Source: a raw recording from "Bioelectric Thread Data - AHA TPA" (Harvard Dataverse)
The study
The authors make fibrin threads seeded with human iPSC-derived cardiomyocytes (WTC-GCaMP6f line), meant to carry excitation between pieces of heart tissue. Here one thread (crossbar) bridges two linear engineered heart tissues (upright bars), on day 2 of coupling.

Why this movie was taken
It is one of a set of unpaced and paced trials testing coupling. The mould was rotated so that the tissue not paced in earlier trials is stimulated, inferred to be the left one. Left panel: raw fluorescence, voltage dye di-4-ANEPPS per the data dictionary. Right panel: -dF/F, 0-5%, black-purple-orange-pale yellow; bright means depolarised. The trigger channel records pulses at 0.29, 2.29, 4.29 and 6.29 s (0.5 Hz); a stimulus does not imply a response. The movie has 409 frames of 20 ms, each averaged from 1 ms frames, covering the whole 8.18 s recording. Change is measured against a running 2 s baseline, lightly smoothed and damped in dim areas. Motion is not corrected, so flicker at edges can be movement; glow beside tissue can be scattered light. Use of a contraction blocker is not recorded. Scale unknown.

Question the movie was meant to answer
When the other tissue is paced at 0.5 Hz, does each tissue and the thread depolarise, when, and in what order, if any?

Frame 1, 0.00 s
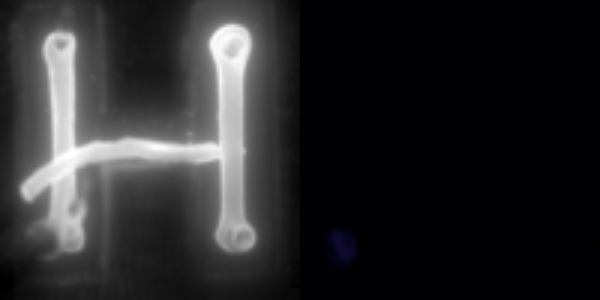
Two engineered heart tissues, each strung between a pair of anchoring ends, are bridged by a fibrin thread seeded with human iPSC-derived cardiomyocytes. The thread crosses the left tissue, with a free end beyond it, and its other end meets the right tissue. In cardiac tissue generally, sodium-channel opening depolarises one myocyte, and current through gap junctions brings its neighbours to threshold, so excitation spreads as a wave. Contact alone does not guarantee this: after two days, thread and tissue cells must have formed enough electrical junctions, and a small source must supply enough current to excite a larger mass. Pacing what is probably the left tissue tests whether excitation crosses both junctions. Human iPSC-derived cardiomyocytes often beat spontaneously too, so a response in the right tissue would count as coupling only if it follows the left and the thread consistently.

For now the preparation appears electrically quiet, 0.29 s before the first recorded pulse: di-4-ANEPPS shows all three structures in the raw image, but the voltage map shows no depolarisation along either tissue or the thread. The only signal is a faint patch at the lower end of the left tissue, beside a blurred, dark object that may be the stimulating electrode. Being weak and confined there, it could be slight movement or baseline error rather than local excitation.

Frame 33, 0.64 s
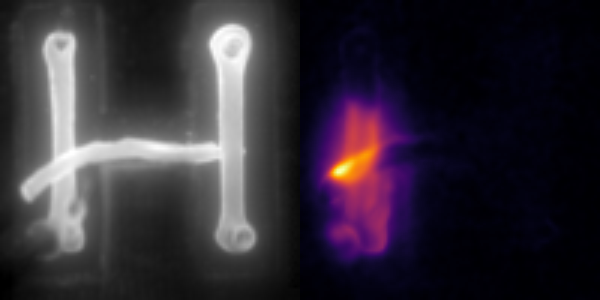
The left tissue is now firing an action potential that travels along its length, starting beside the suspected electrode, just above the lower anchor. Depolarisation is absent just after the 0.29 s pulse, appears there by about 0.40 s, fills the lower anchor a frame or so later, reaches just below the thread by 0.50 s and has passed beyond it by 0.64 s, leaving roughly the upper third unexcited. This timing and origin fit capture of the stimulus, followed by cell-to-cell conduction through gap junctions, and support the left tissue being the paced one. The cells behind the front remain depolarised, as expected during a cardiac plateau.

The thread has begun to fire where it crosses the tissue. Tissue above the crossing depolarises at about 0.58 s, and a much stronger signal rises within the thread itself at about 0.61 s, so its myocytes follow the tissue beneath them. A weak streak along the thread's upper edge was there before the front arrived and may be the contracting tissue tugging the thread, but it is far smaller than this step. Most of the bridging span and the right tissue remain quiet, so transmission across the bridge is not yet shown.

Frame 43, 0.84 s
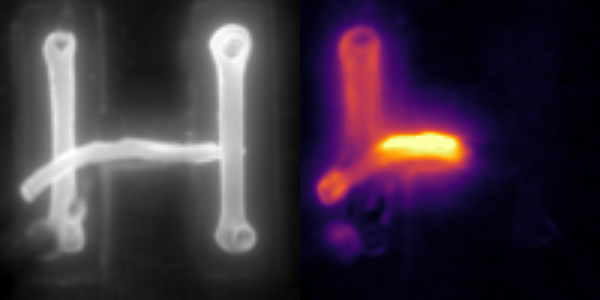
The thread is now carrying its own action potential along its length, so excitation has crossed from the left tissue into it. From the crossing, depolarisation reaches the free end by 0.68 s, where it has nowhere further to go, and also advances along the bridge, covering roughly 60% of the span by 0.84 s. This front fills the thread's width and moves steadily, at roughly four-fifths of the pace of the front in the left tissue, as expected if neighbouring myocytes relay current through gap junctions; tugging would not travel like this. The thread's greater brightness need not mean a larger voltage change, since dye loading, background and movement also affect dF/F.

The left tissue's upper end is excited by about 0.78 s. Its lower end, which fired first, has lost most of its signal, probably through repolarisation, although contraction may contribute near the electrode. The right tissue remains quiet, so the second junction is untested.

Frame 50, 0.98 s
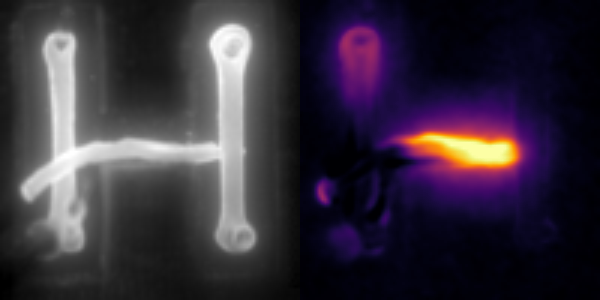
The action potential has now reached the end of the bridge, so the thread has carried excitation across its full span to the right tissue. Its front keeps a steady pace until about 0.92 s, then meets the tissue's near edge at 0.96-0.98 s. The right tissue's cells are still quiet, and the faint glow around the thread is probably scattered light. A delay here would not yet mean block: the thin thread may need time to charge a larger resting mass, or the junctions may be too few.

Behind the front, the left tissue is repolarising in the order it fired, with the signal fading from the crossing upward and its upper end last. The thread near the crossing has lost half its signal by about 0.85 s, roughly 0.24 s after firing, probably as potassium currents outweigh calcium entry. Those cells should remain refractory briefly, preventing immediate re-entry. The ragged dark patches and the persistent upper edge of the thread suggest contraction also distorts this recovery signal.

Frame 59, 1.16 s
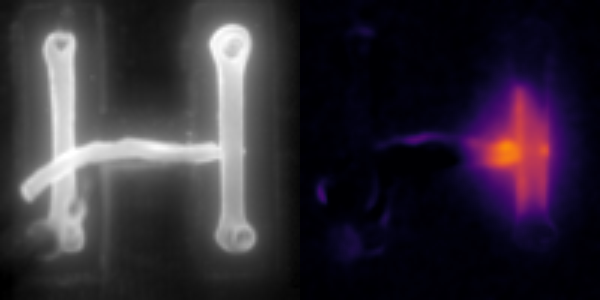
The right tissue is now firing an action potential that begins where the thread meets it, so excitation has crossed the second junction on this beat. The order is left tissue, thread, right tissue. The bridge end fired by 0.96-0.98 s, and tissue cells beside it depolarise at about 1.04-1.06 s. That pause of a little under 0.1 s fits a small source slowly charging a larger resting mass through limited junctions. The thread's plateau probably helped by supplying current throughout. A spot on the tissue's far edge fires at about the same time, 1.04 s, well before the far-edge cells above and below it. A thread front continuing at its steady pace would arrive there then, so the spot is probably the thread's tip emerging from beneath or within the tissue.

From the junction, the front spreads both ways, leading along the near edge and filling the tissue's width by 1.16 s; both ends remain quiet. Scattered light cannot explain a tissue signal that expands while the thread's fades. The thread repolarises toward the right tissue, and the left tissue's upper end has recovered. Later beats must show whether this order repeats.

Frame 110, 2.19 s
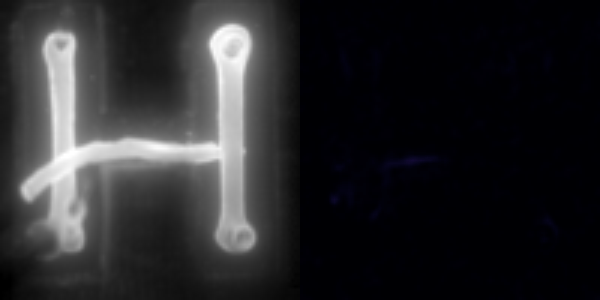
The whole preparation has completed one beat and returned to rest, ready for the second pulse at 2.29 s. The right tissue's action potential reached both anchoring ends by 1.32 s, when cells at the junction were already losing signal. By 1.50 s its middle had repolarised and only the ends stayed depolarised, the upper end, farther from the thread, more strongly. Recovery therefore runs outward from the junction, repeating the firing order and supporting the thread as the entry point. Thin rims at the anchors at 1.68 s are probably late repolarisation mixed with relaxation movement.

The wave did not turn back: the thread's last segment had repolarised by 1.32 s and did not fire again. It was probably still refractory while its neighbours were depolarised, and those neighbours then recovered too. From about 1.84 s no tissue fires spontaneously; the faint streak along the thread's edge stays put, so it is probably residual movement or baseline error. This quiet makes a stimulus-driven beat more likely, though the pause is short.

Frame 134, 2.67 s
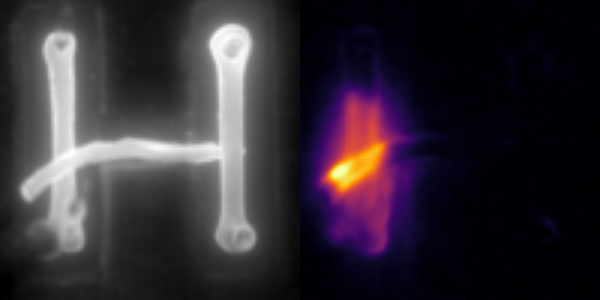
The left tissue has captured the second pulse and has now excited the thread again, so the first half of the sequence repeats. Its cells are quiet at 2.35 s, 0.06 s after the pulse, then fire at the lower end by 2.43 s, a delay similar to the first beat's. This repeat makes spontaneous beating less likely.

The first junction again passes excitation with a lag. By 2.59 s the wave has passed beneath the thread and emerged above it, yet the overlying thread stays dim; it starts to fire at about 2.61 s and by 2.67 s is strongly depolarised across the crossing. The thread therefore follows the tissue under it, with a lag of very roughly 0.1 s, probably while limited gap-junctional current charges it to threshold.

The left tissue's upper end, most of the bridge and the right tissue remain unexcited, while the lower end is already fading, probably as repolarisation begins.

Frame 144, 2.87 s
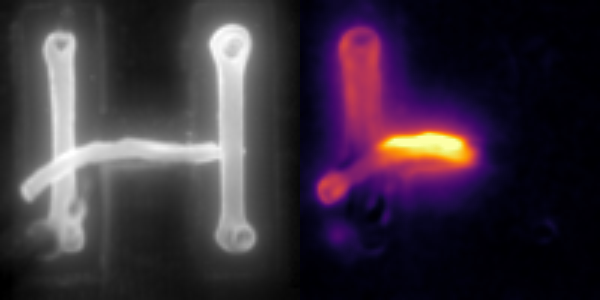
The thread is relaying the second action potential toward the right tissue, closely repeating the first beat. From the crossing, excitation enters the free end by about 2.71 s and advances steadily along the bridge, covering roughly 70% of the span by 2.87 s, about 0.58 s after the pulse. The first beat had reached about 60% at 0.55 s after its pulse. Such similar timing argues that the pacing pulse, rather than an independent pacemaker in the thread, sets its firing. Meanwhile, the left tissue's front travels upward at a slightly faster pace, exciting its upper end by 2.81 s.

Repolarisation follows from the lower end, where dark patches again suggest contraction. The thread over the crossing is fading by 2.87 s, while its free end and the bridge remain depolarised. The crossing fired first and stays depolarised for about as long as the thread on either side, roughly 0.23 s, so recovery follows the firing order and needs no extra pull from the recovering tissue beneath. The right tissue is still quiet, so the second junction is untested on this beat.

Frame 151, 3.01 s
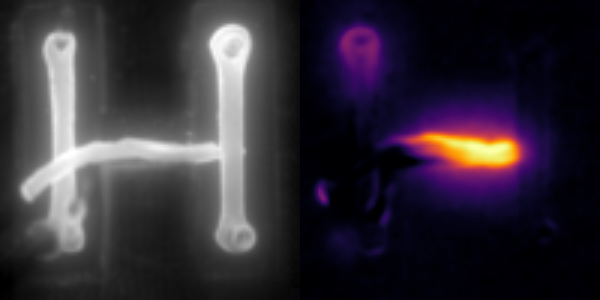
The thread has carried the second action potential across the whole bridge, and its last cells are now depolarised against a right tissue that is still at rest. The front moves steadily, meets the tissue's near edge at about 2.97-2.99 s and gets no further by 3.01 s. That arrival, roughly 0.7 s after the pulse, matches the first beat to within about a frame, so conduction through the left tissue, first junction and thread is reproducible over these two beats. The halt also recurs, consistent with the thread's plateau slowly charging a larger resting mass. The second junction remains untested on this beat: the glow around the thread stops abruptly at the tissue's edge, which argues for scattered light rather than firing there.

Repolarisation follows from the crossing along the thread, while the free end has almost recovered and the left tissue keeps signal only at its upper end. The thread loses signal first along its lower edge, an asymmetry that probably includes contraction-driven movement.

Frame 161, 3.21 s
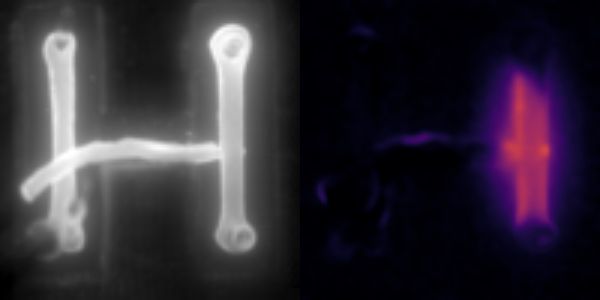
The right tissue has fired from the junction again, completing the left tissue, thread, right tissue sequence for a second beat. Its cells beside the thread depolarise at about 3.04-3.06 s, roughly 0.75 s after the pulse, as on the first beat. The pause of a little under 0.1 s after the thread's arrival also recurs, so the second junction is slow but has not failed in two beats. This repeat makes a coincidental spontaneous beat unlikely.

The front again leads along the near edge, then fills the tissue's width and runs both ways, reaching the lower anchor by 3.21 s while the upper end is still quiet. The far-edge spot again fires with the near edge, at about 3.05 s, and ahead of the far edge around it, supporting a buried thread tip.

The thread's last segment stays depolarised until the tissue beside it fires, then fades by 3.21 s. Its plateau therefore outlasts the delay, probably supplying charging current throughout. The left tissue has essentially recovered.

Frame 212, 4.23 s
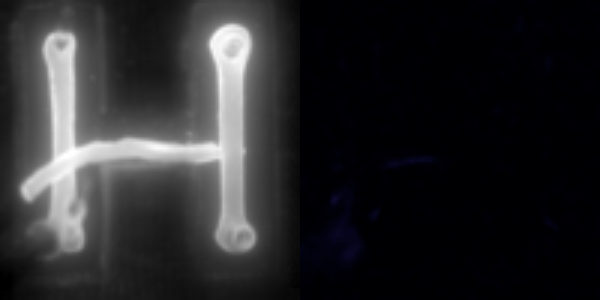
The right tissue has finished its second action potential, and the whole preparation is at rest again 0.06 s before the third pulse. Both anchoring ends are depolarised by 3.37 s, while cells beside the thread have already lost signal. Recovery starts on the near side of the junction, with the far side lagging, so it repeats the firing order across the tissue as well as along it. By 3.55 s mainly the ends remain depolarised, the upper one more strongly, and only faint rims are left at 3.73 s. This is close to the first beat's time course.

The thread does not fire again, so the returning wave finds no excitable path back, probably because of refractoriness and then recovery of its neighbours. No tissue fires spontaneously from about 3.89 s, again favouring stimulus-driven beats.

The thread's faint streak switches from its upper to its lower edge as the tissues recover, supporting movement rather than voltage. The weak patch near the suspected electrode does not spread, so it is probably not excitation.

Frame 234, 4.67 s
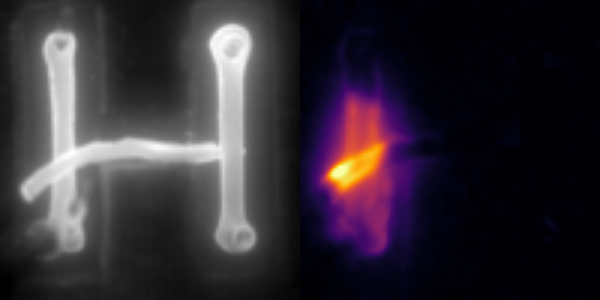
The left tissue has captured the third pulse and has again excited the thread, making three captures from three pulses. Its cells are still at rest at 4.37 s, 0.08 s after the pulse, and the lower end is depolarised by 4.45 s. The wave reaches the thread's lower margin at about 4.53 s, emerges above it by 4.59 s, and the thread fires over the crossing by 4.67 s. At 0.30 and 0.38 s after the pulse, both stages match the second beat, so the first junction's lag is reproducible.

The dim band at 4.59 s separates two excited stretches of tissue, so the wave probably passes through continuous tissue beneath a resting thread, whose unchanging fluorescence masks it. The thread is thus a branch, excited afterwards. It fires first over the tissue and then outward both ways, so its stronger signal toward the free end does not mark the entry point; tissue fluorescence beneath probably dilutes the fractional change over the crossing, though dye loading or movement could contribute.

The lower end is already fading, while the left tissue's upper end, most of the bridge and the right tissue await excitation.

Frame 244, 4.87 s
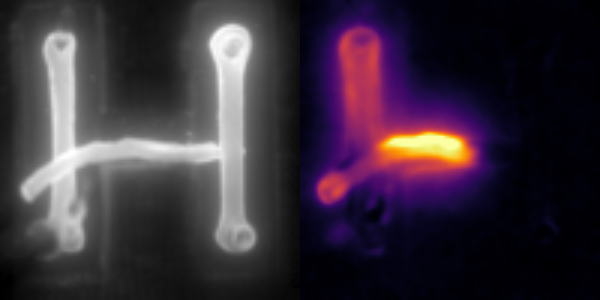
The thread is relaying the third action potential toward the right tissue on the same schedule as before. Excitation fills the free end by about 4.77 s and moves steadily along the bridge, covering roughly 70% of the span by 4.87 s, 0.58 s after the pulse, the same fraction as on the second beat. The left tissue's front climbs slightly faster and excites its upper end by 4.81 s.

The thread is again brightest on either side of the tissue and dimmer over it, as expected if tissue fluorescence beneath dilutes the fractional change there.

The thread over the crossing fades by 4.87 s, about 0.24 s after firing, and the free end is fading too, while the bridge stays bright. This follows the firing order: the bridge fires progressively later with distance from the crossing, and its nearest cells last about as long as those over the tissue. Farther along, the depolarisation lasts slightly longer, perhaps because cells ahead are still depolarised and help sustain it, though contraction could distort these durations. The right tissue remains quiet.

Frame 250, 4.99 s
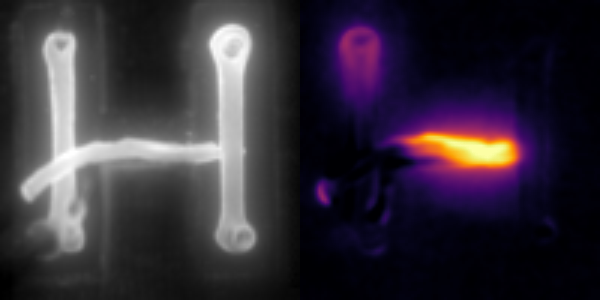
The third action potential has crossed the whole bridge, leaving the thread's last cells depolarised against a right tissue that is still at rest. The front meets the tissue's near edge at about 4.97-4.99 s, roughly 0.7 s after the pulse, so arrival at the second junction is consistent over three beats. The thread front advances evenly until about 4.91 s, then slows by only about a fifth over a short stretch before the tissue edge. The resting tissue may be drawing a little current from the thread's end, but the thread's signal also weakens toward the edge, which makes the slowing look greater than it is. The right tissue's response on this beat is still to come.

Repolarisation follows along the bridge from the crossing, with the lower edge again losing signal first, partly perhaps through contraction. The left tissue remains depolarised only toward its upper end, and the free end keeps just a rim. Neither refires, as expected with refractory cells behind the wave.

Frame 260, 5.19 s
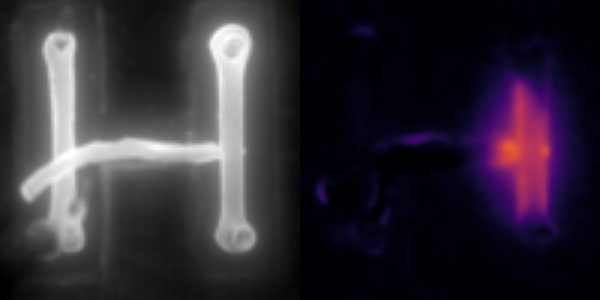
The right tissue has fired from the junction a third time, so three pulses have now produced three complete left tissue, thread, right tissue sequences. Its cells beside the thread depolarise at about 5.04-5.06 s, again roughly 0.75 s after the pulse and a little under 0.1 s after the thread's arrival. So steady a delay suggests a slow but dependable junction at this rate.

The far-edge spot again fires with the near edge, at about 5.05 s. Below the junction the far edge soon catches up, and by 5.15 s depolarisation runs along both tissue edges, barely ahead of the middle, so the buried thread may also excite cells on the far side. The front has travelled about equally far up and down by 5.19 s; it meets the lower anchor first because the thread joins closer to that end.

The thread's signal is already declining before the tissue fires, yet its last segment stays depolarised throughout the delay and fades to a short stump by 5.19 s. Firing tissue may now help sustain that stump. The left tissue has essentially recovered.

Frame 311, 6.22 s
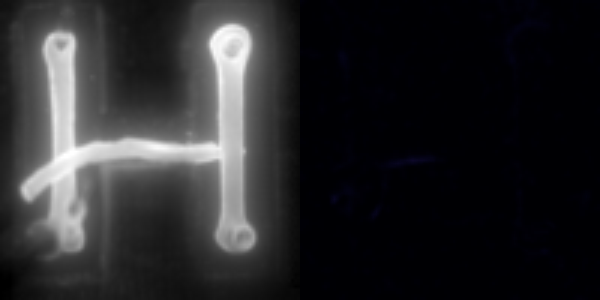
The right tissue has completed its third action potential, and the whole preparation is at rest again 0.07 s before the fourth pulse. By 5.37 s both anchoring ends are depolarised while near-side cells at the junction have already lost signal, under 0.3 s after firing; the far side again lags. By 5.53 s mainly the ends remain depolarised, the upper one more strongly, leaving thin rims at 5.69 s. Recovery again follows the firing order, and the returning path stays silent.

No structure fires spontaneously from about 5.87 s, and the left tissue has been quiet for about 1 s. At 0.5 Hz, each beat therefore starts from a rested preparation, with sodium channels probably fully recovered, which may help explain the steady junction delays. Faster pacing would test these junctions harder. The streak on the thread's lower edge strengthens slightly by 6.22 s without spreading, so it is probably baseline drift or residual movement, not excitation.

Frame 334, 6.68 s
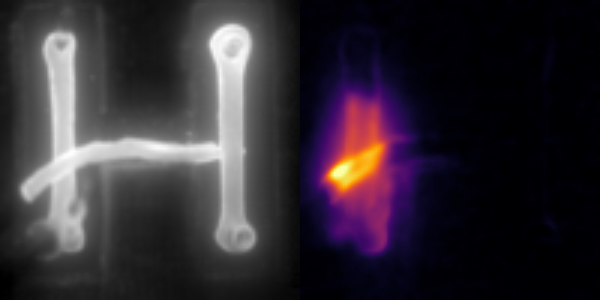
The left tissue has captured the fourth pulse and excited the thread again, making four captures from four pulses. Its cells are at rest at 6.38 s, and by 6.46 s most of the stretch beside the suspected electrode is depolarised, most strongly next to that object rather than at the anchor. Excitation may therefore start there, partly hidden, which could account for some of the roughly 0.1 s latency.

The wave nears the thread's lower margin at 6.52 s, emerges above by 6.60 s and is followed by the thread at 6.68 s. These stages, 0.23, 0.31 and 0.39 s after the pulse, match the third beat, so the first junction shows no sign of fatigue at 0.5 Hz.

The right tissue remains unexcited. Its faint edge streak has switched from the near to the far side, suggesting a slight shift, possibly as the contracting left tissue pulls through the thread. Such mechanical linkage is not electrical coupling.

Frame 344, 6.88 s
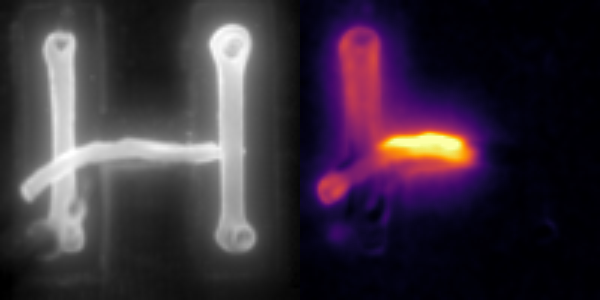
The thread is relaying the fourth action potential toward the right tissue as reliably as before. From the crossing, excitation spreads both ways, filling the free end by about 6.74-6.78 s and reaching roughly 70% of the bridge by 6.88 s, 0.59 s after the pulse. The left tissue's front climbs at a similar pace and excites its upper end by 6.82 s. Matching the second and third beats, this shows no slowing, so the thread cells' excitability and gap-junctional coupling appear stable at 0.5 Hz.

The thread front's upper side leads at first, but by 6.88 s its lower side is slightly ahead, perhaps reflecting uneven cell alignment or coupling, or just the thread's bend. Repolarisation follows from the crossing, so the excited stretch will probably soon move as a block toward the right tissue. Dark patches beside the crossing and in the lower tissue again suggest contraction. The right tissue remains quiet, so the second junction is untested on this beat.

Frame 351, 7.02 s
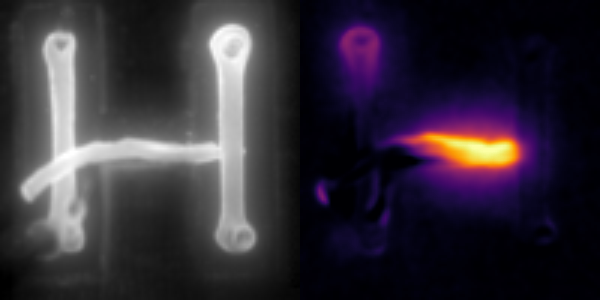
The thread has carried the fourth action potential to the end of the bridge, so its last cells are depolarised against a still-resting right tissue. The front moves evenly until about 6.92 s, slows by roughly a fifth over a short stretch, and meets the tissue's near edge at about 6.96-7.00 s. This arrival, again roughly 0.7 s after the pulse, repeats the third beat's slight late slowing. Current loss into the resting tissue could contribute, but the signal also weakens there and the tissue edge could hide the thread's continuation, so this is weak evidence for loading.

The excited stretch moved as a block: cells near the crossing repolarised while cells ahead fired. With no further advance visible, recovery continues from behind, so the depolarised stretch is starting to shorten, leaving a limited time to charge the tissue. The free end keeps only a rim, and the left tissue only its upper end.

Faint outlines along both edges and the lower anchor of the right tissue are probably a slight pull by the contracting thread, since the tissue between them stays dark.

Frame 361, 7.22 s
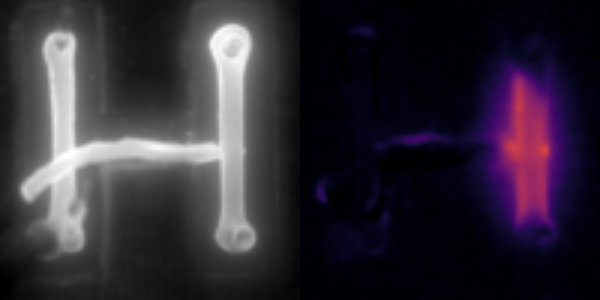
The right tissue has fired from the junction a fourth time, so four pulses have given four complete left tissue, thread, right tissue sequences. Cells beside the thread depolarise at about 7.04-7.06 s, again roughly 0.75 s after the pulse and a little under 0.1 s after the thread's arrival, and the far-edge spot fires with them. The second junction therefore shows no added delay or failure at 0.5 Hz.

By 7.12 s a sizeable stretch of near-edge cells has depolarised almost together; the upward front then moves more slowly, somewhat below the thread's pace. The slow junction probably first charges a patch of tissue large enough to sustain its own wave, although scattered light could widen that patch. Upward, the near edge keeps leading, while downward the front straightens across the tissue toward the lower anchor, perhaps because the buried thread also feeds the far side.

The thread's excited stretch shortens from behind yet outlasts the delay, then nearly vanishes by 7.22 s. The upper anchor remains quiet, and the left tissue has essentially recovered.

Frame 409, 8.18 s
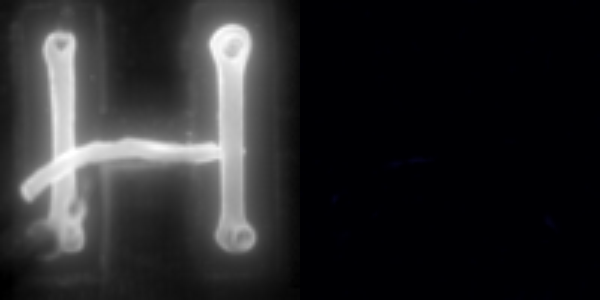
The right tissue has completed its fourth action potential, and the whole preparation is at rest as the recording ends. Both anchoring ends are depolarised by 7.38 s while near-side cells at the junction have already recovered. Mainly the ends remain depolarised at 7.54 s, the upper one more strongly, with thin rims at 7.70 s. The far side again recovers late because it fired late: beside the junction both sides stay depolarised for about 0.3 s, so recovery repeats the firing order across the tissue as well as along it.

No structure fires spontaneously from about 7.86 s. Thus each of four pulses gave one response in the order left tissue (about 0.15 s), thread (0.3 s at the crossing, 0.7 s at the bridge end), right tissue (0.75 s). This strongly supports one-to-one electrical coupling through the thread at 0.5 Hz, in this direction and preparation. Faster pacing and cutting the thread would be the stronger tests.

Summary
The left tissue, the thread and the right tissue act as one relay of excitable cells, probably joined by gap junctions. On each of four beats, a pulse (0.29, 2.29, 4.29, 6.29 s) is followed within about 0.15 s by depolarisation of the left tissue's lower end, starting beside the suspected electrode. The wave climbs beneath the thread, which fires over the crossing roughly 0.32 s after the pulse. Excitation then spreads into the free end and along the bridge, at about four-fifths of the left tissue's pace, reaching the right tissue's near edge at about 0.67 s. After a further pause of a little under 0.1 s, the right tissue fires at the junction at about 0.75 s, and the wave runs to both anchoring ends. Each region recovers about 0.23-0.34 s after firing, largely in firing order, though movement distorts the recovery signal. The wave never returns, probably because the cells behind it are refractory. All structures are quiet from about 1.6 s after each pulse until the next, or until the recording ends.

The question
Yes: both tissues and the thread depolarise once after every pulse, in the order left tissue, thread, right tissue. By half-rise, the left tissue's lower end fires at about 0.43, 2.43, 4.43 and 6.43 s, the thread over the crossing at 0.61, 2.61, 4.61 and 6.61 s, the end of the bridge at 0.96, 2.96, 4.97 and 6.97 s, and the right tissue beside it at about 1.04-1.06, 3.04-3.06, 5.04-5.06 and 7.04-7.06 s. Each step repeats to within about a frame, and two repeat recordings of this preparation show the same order with nearly the same delays. The movie answers the question clearly for this preparation, rate and direction. It strongly supports electrical coupling, but does not exclude other routes as cutting the thread would. The preparation does beat spontaneously in an unpaced recording, at irregular intervals, so the fixed delay after each pulse, rather than the quiet between beats, is the stronger evidence for pacing.

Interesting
1. Both thread-tissue junctions add a pause of very roughly 0.1 s without failing. This could reflect few gap junctions or, at the right tissue, a small source charging a large mass, a geometry known to be prone to conduction block [PMC4217357]; the thread's front slows only slightly before the edge, which is weak support. I am confident of both pauses but unsure of their cause. In a 1.5 Hz recording of this preparation the left tissue follows every pulse, but the thread's lag lengthens and it skips two beats, while the right tissue follows each thread beat. The first junction is therefore probably the weaker link. Partial gap-junction block and connexin-43 staining at each junction would test this.

2. The right tissue's far-edge spot fires with the near edge on every beat, about 0.05 s before the far-edge cells around it and just when a thread front at steady pace would arrive. The thread probably passes within or beneath the tissue and may excite both sides. This is moderately likely, though dye depth or scattered light could contribute. Confocal imaging with labelled thread cells, plus faster mapping, would test it.

3. The thread's depolarisation lasts about 0.23 s near the crossing and about 0.27 s toward the right tissue, slightly less than the roughly 0.3 s in the tissues. Cells still depolarised ahead, and at the end the slowly charging tissue, could alter its recovery. I have low confidence, since contraction could mimic this. Repeating the mapping with a contraction blocker and ratiometric dye would help.

